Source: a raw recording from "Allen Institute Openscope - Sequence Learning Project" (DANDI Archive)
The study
Head-fixed mice on a running wheel passively watch three 2 s greyscale natural movie clips (A, B, C) while a multi-plane two-photon microscope images four visual cortical areas at two depths each. Training sessions repeat A-B-C for 50 min, then 20 min of random order; random-order sessions with grey screens come before and after training.

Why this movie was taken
It is one of many recordings, collected to ask whether cortical neurons come to predict a learned sequence, and was not chosen for what it shows. It is an excerpt of a training session (repeats 108-118 of 500, 11 min in; 2 earlier training sessions). Awake male mouse 683238, Cux2-CreERT2;Camk2a-tTA;Ai93: GCaMP6f in upper-layer excitatory neurons, brighter when a cell fires. Anteromedial visual cortex (AM), one plane, 169 µm deep. Left: fluorescence. Right: dF/F against each pixel's median in this clip, black 0% to white +31%; decreases are not shown. Flickering speckle is noise. 142 frames over 59.32 s, about 0.42 s apart, each averaging 4 raw frames; 1.2 µm pixels; smoothed, motion-corrected. Clips run back to back: A starts at 4.8 s, B at 6.8 s, C at 8.8 s, then about every 6 s each. Running speed is 0 throughout.

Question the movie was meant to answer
Do cells in this field change brightness during the sequence, which ones, when, and is any change tied to a particular clip or repeated across cycles?

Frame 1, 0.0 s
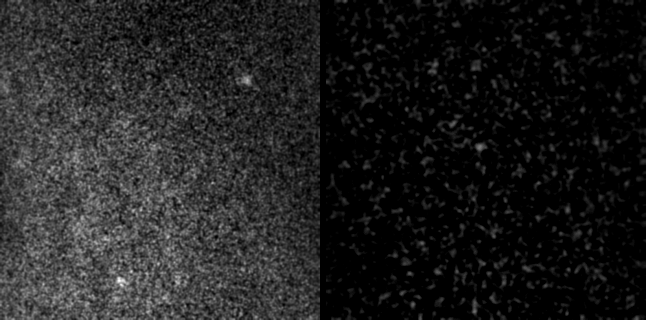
The tissue is layer 2/3 of the anteromedial visual area (AM), where Cux2-driven GCaMP6f sits in excitatory pyramidal cells. When such a cell fires, voltage-gated channels admit calcium, which binds GCaMP6f and brightens it within about a tenth of a second. The calcium is then cleared and the signal fades over roughly a second, so a burst should outlast one or two of these frames. AM lies beyond primary visual cortex and receives input from it, from other visual areas and from thalamus. In other work, upper-layer cells respond sparsely, often to particular movie segments and not on every repeat. This mouse has already seen A-B-C many times, so a cell could follow image content, anticipate the next clip, or fire with internal state; running cannot contribute here, because the animal is still.

Counting back from the stated onsets, clip A is a little over halfway through. The population looks quiet: diffuse fluorescence, probably from out-of-focus neuropil, dominates, with just two compact bright spots. Neither spot stands out in dF/F, so they probably reflect high resting fluorescence rather than firing now. One small dF/F patch near the centre of the field slightly exceeds the speckle, too weak to call a response from a single frame.

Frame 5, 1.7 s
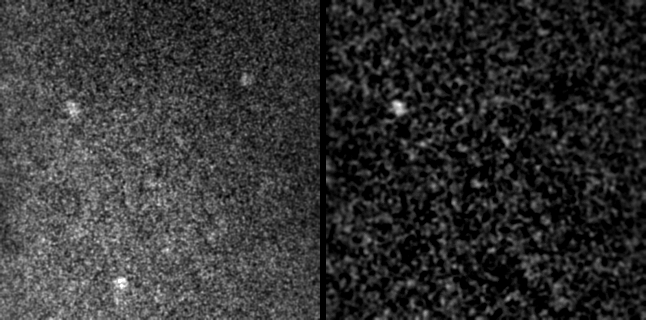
One layer 2/3 cell has probably just fired a burst. A soma-sized spot absent at 1.3 s stands out at 1.7 s in both fluorescence and dF/F, in the upper left of the field, far to the left of the upper resting bright spot. Such a jump within one frame suits rapid calcium entry and binding to GCaMP6f. Clip B began at about 0.8 s, so the rise falls roughly 0.5 to 0.9 s into B. That is late for a simple onset response and more like drive from a particular segment, but one event cannot separate this from spontaneous firing.

Fluorescence also rose across the whole field from 1.3 s, by nearly the same amount in dim and bright tissue. Neuropil activity should scale with the local indicator, so stray monitor light reaching the detector is the likelier source. It lifts the dF/F speckle everywhere but cannot make one soma stand out from its surroundings. The upper resting spot kept its contrast within noise, so nothing points to a focus shift.

The central patch at 0.0 s was gone by 0.4 s, so it was probably noise.

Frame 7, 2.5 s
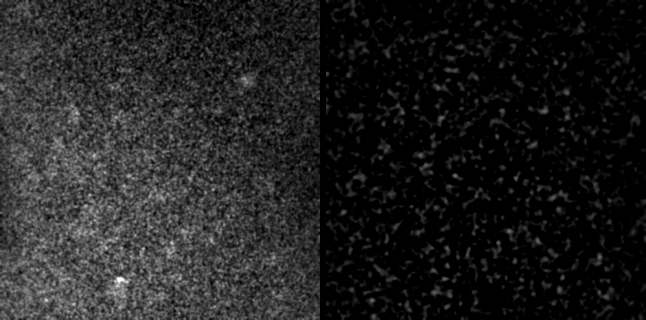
The cell that fired in clip B is returning to rest, with no visible sign of a second burst. Its dF/F spot was weaker and smaller at 2.1 s and had sunk into the speckle by 2.5 s, leaving only a faint trace in fluorescence. A rise within one frame and a fall over about two is what a brief GCaMP6f transient looks like: firing stops, pumps and exchangers clear calcium, and the indicator releases it. This strengthens the reading of a short burst, since sustained drive through the rest of B should have kept the cell bright.

Fluorescence also fell across the field by 2.5 s, again about equally in dim and bright tissue, as stray light from a darkening movie would. The cell's fall is nevertheless its own: measured against its immediate surroundings, its signal dropped by more than a third by 2.1 s and was within noise by 2.5 s. No other soma has become active. B has about 0.3 s left, so the next test is whether this cell fires again midway through B in the following cycle, near 7.3 to 7.7 s.

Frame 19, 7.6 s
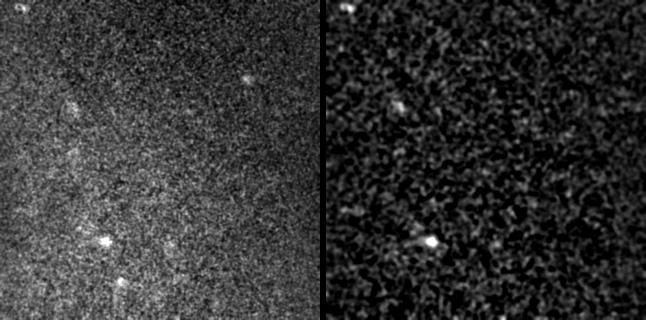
The cell that fired in the first B fires again in this one. The same upper-left soma, where the faint trace remained at 2.5 s, rises in dF/F by 7.6 s, about 0.8 s into B, close to its earlier phase. Two matching cycles favour drive by a particular segment of B, but chance remains possible. Two other cells join it, one near the lower resting spot (the strongest so far) and one in the upper left corner; both begin to rise at 7.2 s, slightly before it. The newcomers were not active in the previous B, so the ensemble varies between repeats.

Different cells fired in A. One near the lower edge rose between 4.6 and 5.0 s and peaked at 5.5 s; A began at 4.8 s, so late C, anticipation of A or A's onset could explain it. Another, below and left of the upper resting spot, rose from 5.9 s, peaked at 6.3 s, about 1.5 s into A, and was fading by 6.7 s. That is late enough to suit a segment of A. No soma clearly fired in C. The background also jumped at the start of C and briefly at A's onset, so its changes are not confined to B.

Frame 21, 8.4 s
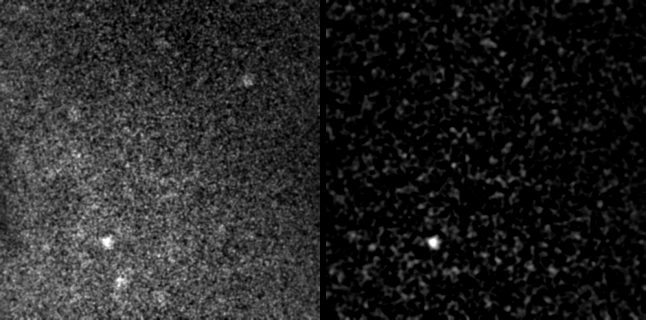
The strongest cell, next to the lower resting spot, probably keeps firing through late B while its partners fall silent. It remains bright in fluorescence and dF/F at 8.0 and 8.4 s, more than 1 s after it began to rise. After a brief burst GCaMP6f should be dimming by now, so repeated spikes are likely replenishing calcium, although dF/F display saturation could hide some decay.

The upper left corner cell had faded by 8.0 s. The cell that fired in both Bs was slightly weaker at 8.0 s and lost in the speckle by 8.4 s, again a short transient, repeating its earlier course. A weaker cell to the right of the strongest one was active from 7.2 to 8.0 s and gone by 8.4 s, so it was probably a fourth, small participant. A patch near the top edge at 8.0 s was too brief to call.

Fluorescence fell across the field by 8.4 s, as it did late in the previous B and by a similar amount everywhere, as stray monitor light would. The weaker cells also fell relative to their own surroundings, so their recovery is real.

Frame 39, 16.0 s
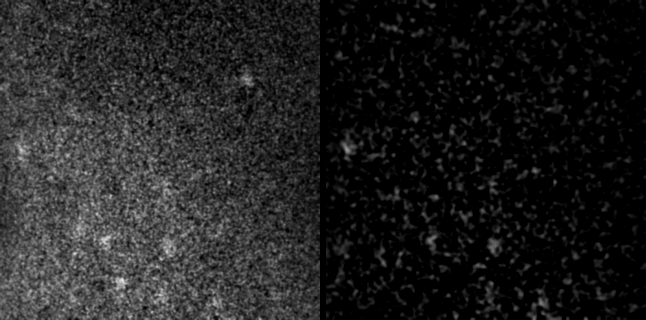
The layer 2/3 population fires its broadest burst so far, late in A. C held only a weak lower-right cell at 10.1 s until one cell right of centre, below mid-field, rose at 10.5 s, 1.7 s into C, and peaked at 11.4 s. It started before A, so late-C drive, anticipation or spontaneous firing fits better than A's onset. By 12.2 s, about 1.4 s into A, that cell and seven others were active together. One is the cell below and left of the upper resting spot, at nearly the phase of its previous A response. The previous A showed only two active cells, so the same clip recruits very different numbers, probably through varying excitability or shared recurrent input.

The set then turned over. In B the upper-left soma of the first two Bs lit again at 13.5 s, its third B running, which strengthens drive by a mid-B segment. A lower-edge cell bright then had been rising since late A. By 14.7 s two others were active, fading through early C; only weak activity, clearest at the left edge, remains at 16.0 s.

The strongest B cell brightened in A too and stayed weak at 14.7 s, weakening its link to B. Its ring shape at 13.5 s suits nucleus-excluded GCaMP6f. Background again rose and fell about equally everywhere, as monitor light would.

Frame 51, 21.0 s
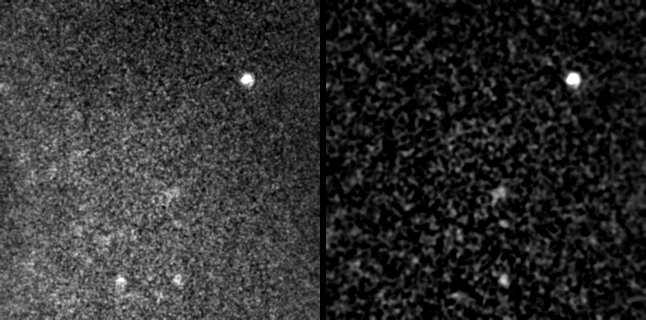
The upper bright cell fires its first strong burst seen so far, so it is not merely a steady resting spot: its soma is alive and responsive. It was at rest until 19.8 s, about 0.9 s into B, saturated in dF/F by 20.2 s and still bright at 21.0 s, just into C. Residual calcium or continued spiking could explain this persistence. It showed no comparable response in earlier Bs, so B content alone does not suffice.

A was quiet at onset; a soma right of the lower resting spot was then bright at 17.7 and 18.5 s and fading by 19.4 s. Three others joined by 18.5 s, and all four had fired together late in the previous A, though that group was larger. Late A is thus a recurring time of co-firing by partly the same cells. One of them, below and left of the upper bright cell, peaked at 18.1 s, 1.3 s into A, its third A running, and becomes a candidate for clip-locked drive. The corner cell flashed at 18.9 s, as B began. The upper-left mid-B soma showed only a faint rise near 19.8 s: right in place and phase, but close to the noise.

The background rose in B again, as much in the dim upper right as elsewhere, which favours monitor light over neuropil.

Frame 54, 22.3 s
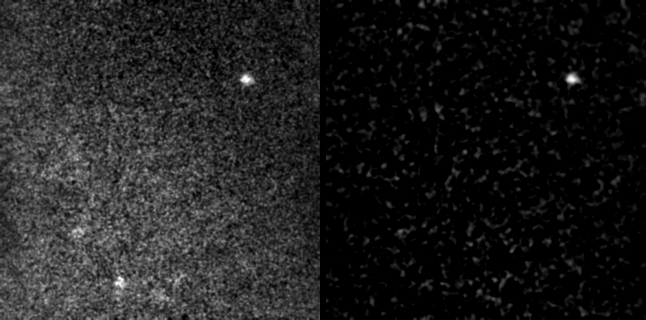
The upper bright cell is still recovering from its late-B burst while most of layer 2/3 falls quiet through C. Its soma dims from 21.0 s but remains clear in fluorescence and dF/F at 22.3 s, about 2 s after it was first seen saturated. That is slow for a brief GCaMP6f transient. Further spikes probably topped up its calcium, though a large calcium load or strong indicator buffering in this bright cell could also prolong the decay. The persistence therefore need not mean a response to C.

Two weaker patches, one near the centre and one right of the lower resting spot, had sunk into the speckle by 21.5 s, as after short bursts in late B or at C onset. A faint soma-sized patch near the right edge appears at 21.5 s, about 0.7 s into C, lingers at 21.9 s and is gone by 22.3 s: a possible small C transient, so far unrepeated.

The background jumped at the start of C, as in earlier cycles, then fell steadily. A fixed course for each clip, shared equally by dim and bright tissue, is what monitor light would give.

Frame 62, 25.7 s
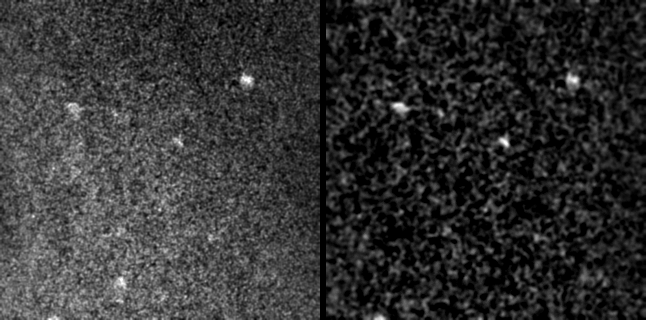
The upper bright cell fires again in A, so its activity is not confined to B. Its soma had only partly recovered by 22.7 s, just before A, then rose again by 23.1 s, about 0.3 s into the clip, and saturated in dF/F by 23.6 s; only new spikes explain that reversal. The early rise leaves A's onset, anticipation or spontaneous firing open. The dimming through C fits leftover calcium better than a response to C. The neighbour below and left of it joined at 24.0 s, 1.1 s into A, and was fading by 24.8 s. This is its fourth A running, each at 1.1 to 1.7 s, which makes it a strong candidate for drive by a late segment of A, even in a cycle with little other co-firing.

By 25.7 s, about 0.9 s into B, three others become active: the upper-left soma, one just above the centre and one at the lower edge. The upper-left soma is the one seen in the first three Bs, at the same phase, so mid-B drive gains support despite its near silence in the last B. The lower-edge cell was not among its earlier partners.

The background rises in B again, including where no somata respond, lifting the speckle and making the upper cell's apparent regain at 25.7 s unreliable.

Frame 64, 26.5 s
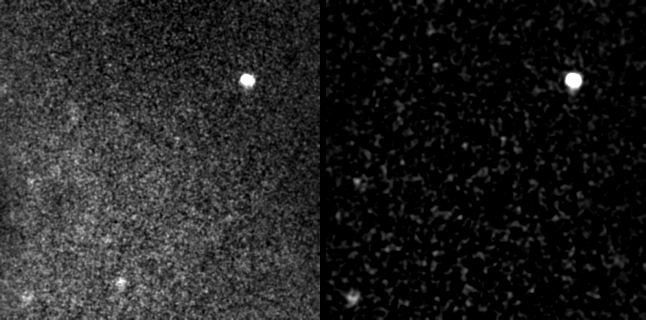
The upper bright cell fires strongly in late B for a second cycle running, which strengthens the case for drive by a late segment of this clip. Its soma was modest at 25.7 s and saturated in dF/F by 26.1 s, about 1.3 s into B; last cycle it rose between about 0.9 and 1.4 s into B. It stays saturated at 26.5 s while the background falls, so stray light or neuropil cannot explain the signal. Its silence in the first Bs and its burst in A still argue against fixed B selectivity; excitability or internal state may gate the response.

The mid-B cells are recovering: the upper-left and central somata weaken by 26.1 s and are essentially lost by 26.5 s, and the lower-edge cell drops out even sooner, as after short bursts. A faint, partly ring-like soma in the lower left corner appears only at 26.5 s, probably a new late-B transient. Activity thus passes between cells within B rather than rising together.

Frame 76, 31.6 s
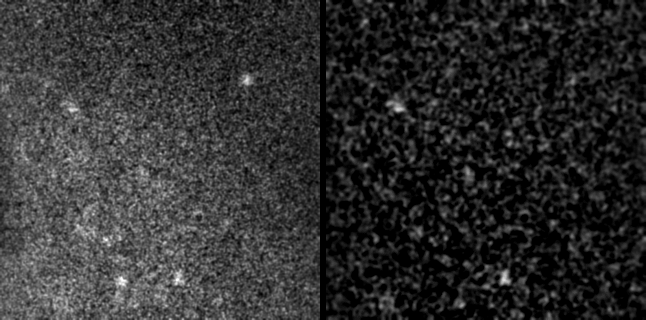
Layer 2/3 activity passes from a quiet C to a late-A group, then to the upper-left cell in B. The upper bright cell recovers through C and approaches baseline by 29.9 s. Its slow, smooth fall shows no C re-firing, nor the strong A burst of the last cycle, so A does not drive it reliably.

The soma right of the lower resting spot begins to rise at 29.4 s and saturates in dF/F by 29.9 s, about 1.1 s into A. It remains bright at 30.7 s and fades by 31.6 s, repeating its timing of two cycles ago; with its weaker response at 12.2 s this is its third A, though it skipped the last one. The upper cell's lower-left neighbour is active at 29.9 and 30.3 s, its fifth A running at nearly the same phase. The right-of-centre cell of earlier late-A groups joins by 30.3 s and a ring-like central soma by 30.7 s, supporting late A as a recurring time of co-firing.

At 31.6 s, 0.8 s into B, the upper-left soma lights, as it has clearly in five of the six Bs so far and perhaps faintly in the other. That repetition makes mid-B drive likely. The lower cell's remaining signal is probably calcium left from A.

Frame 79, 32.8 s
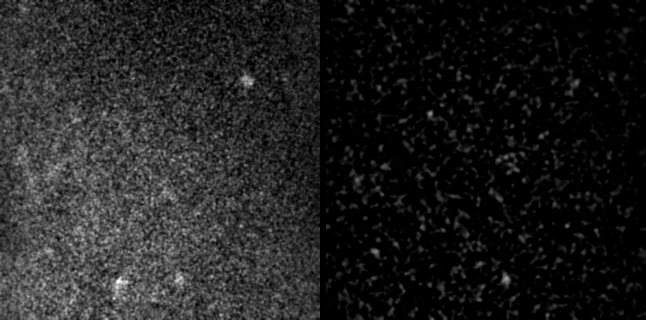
The upper bright cell skips its late-B burst this cycle. After strong responses in the previous two Bs, its soma stays near resting level from 31.6 to 32.8 s, with little dF/F signal through the phase when it had saturated. Late-B images therefore do not drive it reliably; excitability, internal state or variable input probably gates any response, and two matching bursts could still be coincidence.

The upper-left mid-B cell recovers quickly, weaker at 32.0 s and lost by 32.4 s, a short transient like its earlier ones. The soma right of the lower resting spot, active since late A, remains faintly above the speckle as C begins. Because the background has fallen, this signal is its own: slow calcium clearance or a few added spikes.

The upper left corner cell brightens weakly from 32.0 to 32.4 s and keeps a trace at 32.8 s, probably a few spikes late in B. A left-edge patch at 32.4 s is too brief to call. The late-B background fall recurs without a somatic burst, as expected if it reflects the movie's light rather than the cells.

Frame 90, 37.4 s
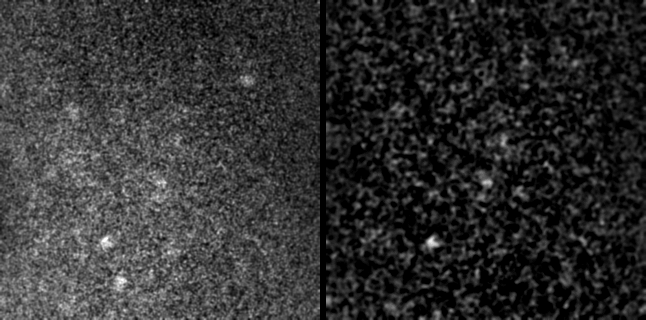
Layer 2/3 falls quiet after C, then again co-fires late in A, but with a different leading cell. The upper-left corner cell of 7.6 s, already weakly rising at the end of B, is bright by 33.2 s, 0.4 s into C, fades from 33.7 s and is lost by 34.5 s. With its earlier activity in B and at B's onset, it looks poorly tied to one clip. The population is near silent 0.5 s into A.

The soma just above the lower resting spot, the strong cell of the second B, is active by 35.8 s (1.0 s into A), peaks at 36.6 s and remains bright but weaker at 37.4 s. The further rise suggests added spikes; the later fading, net calcium clearance. The soma below and left of the upper bright cell fires again, peaking at 36.2 s, 1.3 s into A, still strong at 36.6 s and lost by 37.4 s. This is its sixth A running, always between about 1 and 1.7 s, so drive by a late-A segment is now likely.

The upper bright cell and last cycle's leading A cell show no clear burst in A, so most membership stays variable. Central and upper-left patches at 37.4 s are uncertain amid B's raised background.

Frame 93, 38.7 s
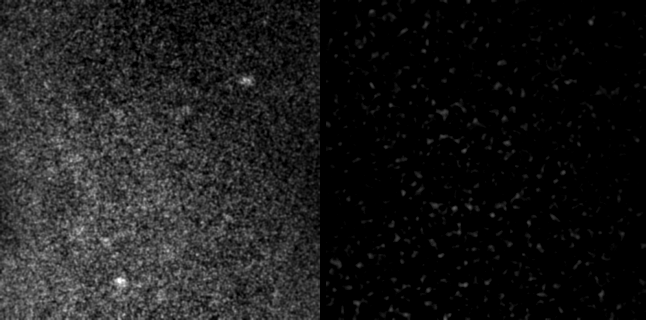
The layer 2/3 cells active around late A and mid-B fall silent, and B ends without a late burst. The soma above the lower resting spot stays visible until 37.9 s, about 2 s after it was first seen active, then almost vanishes from dF/F by 38.3 s, leaving a faint trace in fluorescence. Measured against its surroundings it declines smoothly from its 36.6 s peak, halving in about 1.3 s, so net calcium clearance suffices. The abrupt disappearance is mostly the falling background taking the remaining signal below the display floor.

The faint upper-left patch becomes a clear soma at 37.9 s, about 1.1 s into B, and is lost by 38.3 s. It sits where the earlier mid-B cell does and has now responded clearly in six of seven Bs, making it a strong candidate for clip-locked drive, though its strength varies. The central patch did not persist.

The upper bright cell again shows no late-B burst. By 38.7 s dF/F has dropped almost everywhere, so weak transients could be hidden.

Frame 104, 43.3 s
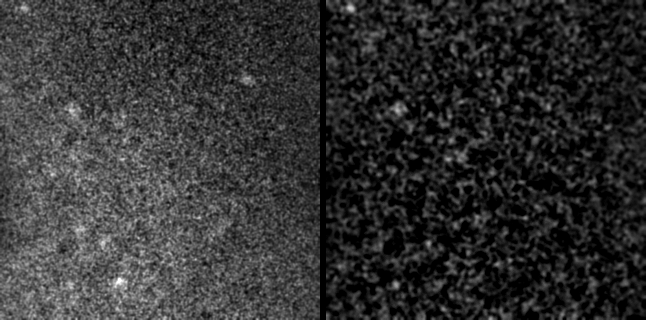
The usual late-A group fails to appear this cycle, while the mid-B cell fires again. Only faint patches stand out at 41.7 and 42.5 s, about 0.9 and 1.7 s into A. Even the upper bright cell's lower-left neighbour, active in each of the previous six As, stays within noise throughout, so the images of A are not sufficient; a shared drop in gain or arousal could silence it together with the group.

Instead, single cells show weak activity at other times. A left-edge soma is faintly active at 39.5 and 40.4 s in C. A soma right of the lower resting spot, about 10 µm below the earlier late-A cell and so probably distinct, is weakly active at 40.4 s, before A begins; anticipation is possible, but so is spontaneous firing. A patch left of the upper bright cell flashes in one frame at 41.2 s, 0.4 s into A.

At 43.3 s, 0.5 s into B, the upper-left soma rises with the corner cell. It has now responded clearly in seven of eight Bs. Both exceed the raised background, which also rose at the start of C, as in previous cycles.

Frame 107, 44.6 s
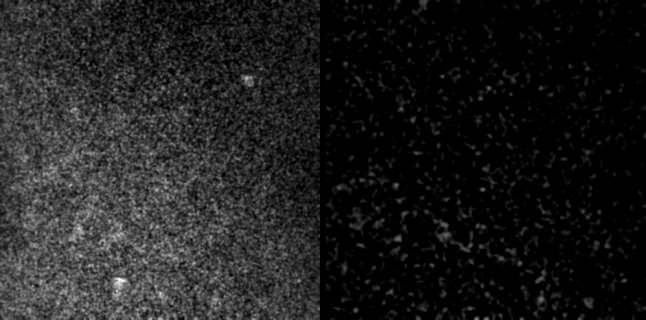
The upper-left layer 2/3 cell completes another short mid-B transient, and no late-B burst follows. Its soma stays active at 43.8 s, about 1.0 s into B and slightly more concentrated in dF/F, then weakens by 44.2 s and is lost by 44.6 s. Activity spanning roughly 0.5 to 1.3 s overlaps its earlier phases, so drive by a mid-B segment remains the best explanation for its repeated firing.

The corner cell holds its signal at 43.8 s and is gone by 44.2 s, an equally short transient. Its earlier C response makes it less B-specific.

The upper bright cell shows no dF/F burst for a third successive late B, further weakening the idea of reliable drive there. A faint, partly ring-like patch above the lower resting spot at 44.6 s could be a soma starting to respond, but it is weak. The background falls again late in B and could hide small transients, but both somata also fall relative to their surroundings.

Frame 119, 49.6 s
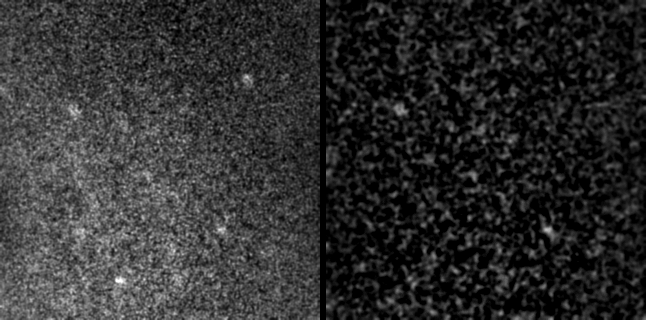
Layer 2/3 is unusually active in C this cycle, so C is not reliably quiet. Two somata near the lower edge are already bright at 45.0 s, 0.1 s into C, so they probably began firing as B ended; a left-side soma joins at 45.4 s. By 46.3 s only one lower-edge cell remains clear, joined by a ring-like soma on the left and another right of centre, below mid-field, all despite a low background.

That right-of-centre cell saturates by 46.7 s, still in C, and is already dimming as A begins. A's onset cannot have started it; late-C drive, anticipation or spontaneous firing could. It lies nearly 40 µm from the cell that rose late in C at 10.5 s, so different cells fire at this phase in different cycles. Its weak return at 49.2 s, early in B, suggests a few new spikes.

Late A again recruits a few cells around 48.0 s. The upper bright cell's lower-left neighbour peaks at 48.4 s, 1.5 s into A, its seventh response in eight complete As. All but the right-of-centre cell's return are lost by B's onset. The upper-left soma then lights 0.8 s into B, as it has in every B so far except for one near-noise response, further strengthening clip-locked drive.

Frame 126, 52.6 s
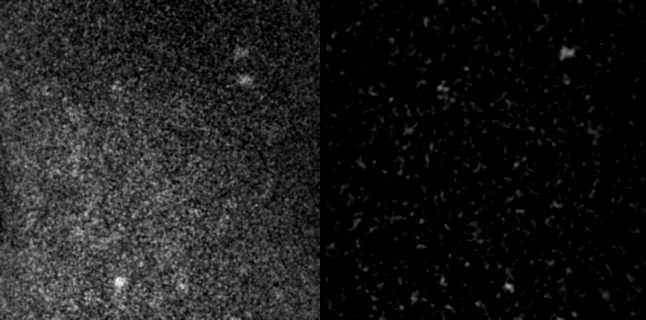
Layer 2/3 closes B with one late burst, then a few cells fire separately through C. The upper-left soma fades by 50.1 s to a faint trace at 50.5 s, another short mid-B transient. The right-of-centre cell is lost by 50.1 s, so its return was brief. The upper bright cell shows no late-B burst for a fourth cycle, making its two earlier bursts look gated by state or coincidental.

A lower-right corner soma, at most hinted at by 50.5 s, is strongest at 50.9 s, just as C begins, and has decayed by more than half at 51.3 s, so its spikes probably came at the end of B. The same cell was bright late in B at 14.3 to 14.7 s, but in few other cycles. A soma just above the upper bright cell then rises at 52.2 s and strengthens by 52.6 s, 1.8 s into C. The background is falling, so this is its own calcium, and the two-step rise suggests continued spiking.

The soma just below the late-A cell, right of the lower resting spot, is also weakly active at 52.6 s, probably the one active late in C at 40.4 s. Anticipation of A, drive by late C and spontaneous firing all remain possible.

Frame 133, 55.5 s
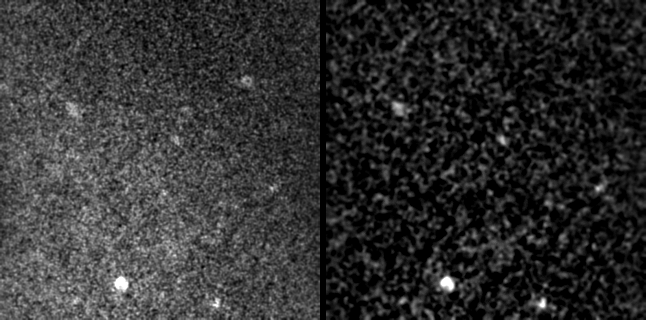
The lower bright layer 2/3 cell fires its first clear strong burst, showing that it too is a responsive cell and not merely a steady resting spot. Its soma was near resting level at 54.7 s, saturated in dF/F by 55.1 s, about 0.3 s into B, and remains so at 55.5 s. B's onset could drive this, but no comparable burst occurred in earlier Bs, so late-A input or spontaneous firing remains possible.

The late-C pair stopped firing early in A, gone or nearly so by 53.4 s, and A stayed sparse. The upper bright cell's lower-left neighbour nonetheless gives its strongest response at 54.3 s, 1.4 s into A, fading through 54.7 and 55.1 s. It has now fired in eight of nine complete As, always late in the clip, so drive tied to a late-A segment is well supported.

The upper-left soma lights at 55.5 s, 0.7 s into B. It has a clear response in nine of ten Bs and a near-noise one in the other. A lower-edge cell, bright from 55.1 s, and two weaker central and right-side somata are also active in B, above its raised background. The lower-edge cell also fired around A's onset at 5.0 s and C's onset at 45.0 s, so no clip claims it.

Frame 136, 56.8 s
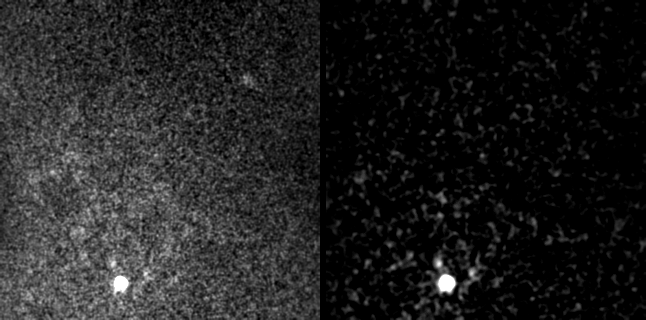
The lower bright cell fires a second burst at the end of B. Its soma shrinks and weakens in dF/F by 56.0 s as calcium clears, regains slightly at 56.4 s, then at 56.8 s becomes the broadest and brightest seen here while the background falls. Only fresh spikes readily explain such a rise. C has yet to begin, so late-B drive or intrinsic bursting fits better than a response to C; anticipation is possible, but no comparable burst occurred in earlier cycles. Two small patches beside the soma could be its calcium-filled proximal dendrites, or neighbouring cells.

The upper-left soma weakens by 56.0 s and is lost by 56.4 s, again a short mid-B transient. The lower-edge cell drops out just as fast. A soma above and right of the lower cell appears only at 56.0 s, probably the weak cell that fired in B at 7.2 to 8.0 s. The upper bright cell misses late B for a fifth cycle.

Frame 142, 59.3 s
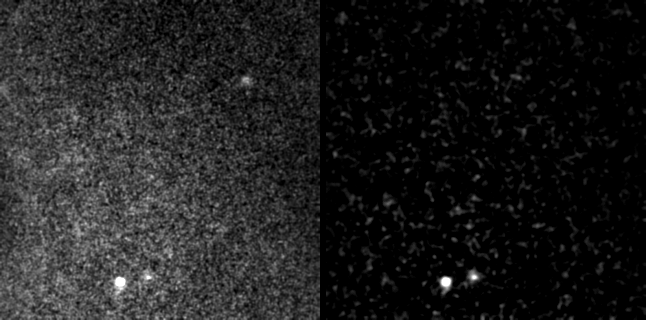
The lower bright cell recovers slowly through C, while a layer 2/3 soma to its right fires on its own schedule. The lower cell's saturated area shrinks steadily but is still bright at 59.3 s, 2.5 s after its burst. This suggests slow clearance of a large calcium load, perhaps prolonged by a few spikes, rather than a response to C.

The right-hand patch strengthens from 56.8 to 58.1 s as the lower cell fades, and sits about 35 µm from it, so it is a separate cell, not a dendrite. The patch above the lower cell is lost by 57.6 s and remains ambiguous. The right-hand soma lies well apart from the one active late in C at 40.4 and 52.6 s, so this is a cell without a clear earlier burst. Its rise begins at the end of B, and its dip at 58.5 s and regain at 58.9 s exceed any background change around it, suggesting renewed spikes. It weakens 0.5 s into A, so anticipation remains unproven.

Overall, the upper-left mid-B cell and the late-A neighbour of the upper bright cell are the two good clip-locked candidates; most others fire irregularly.

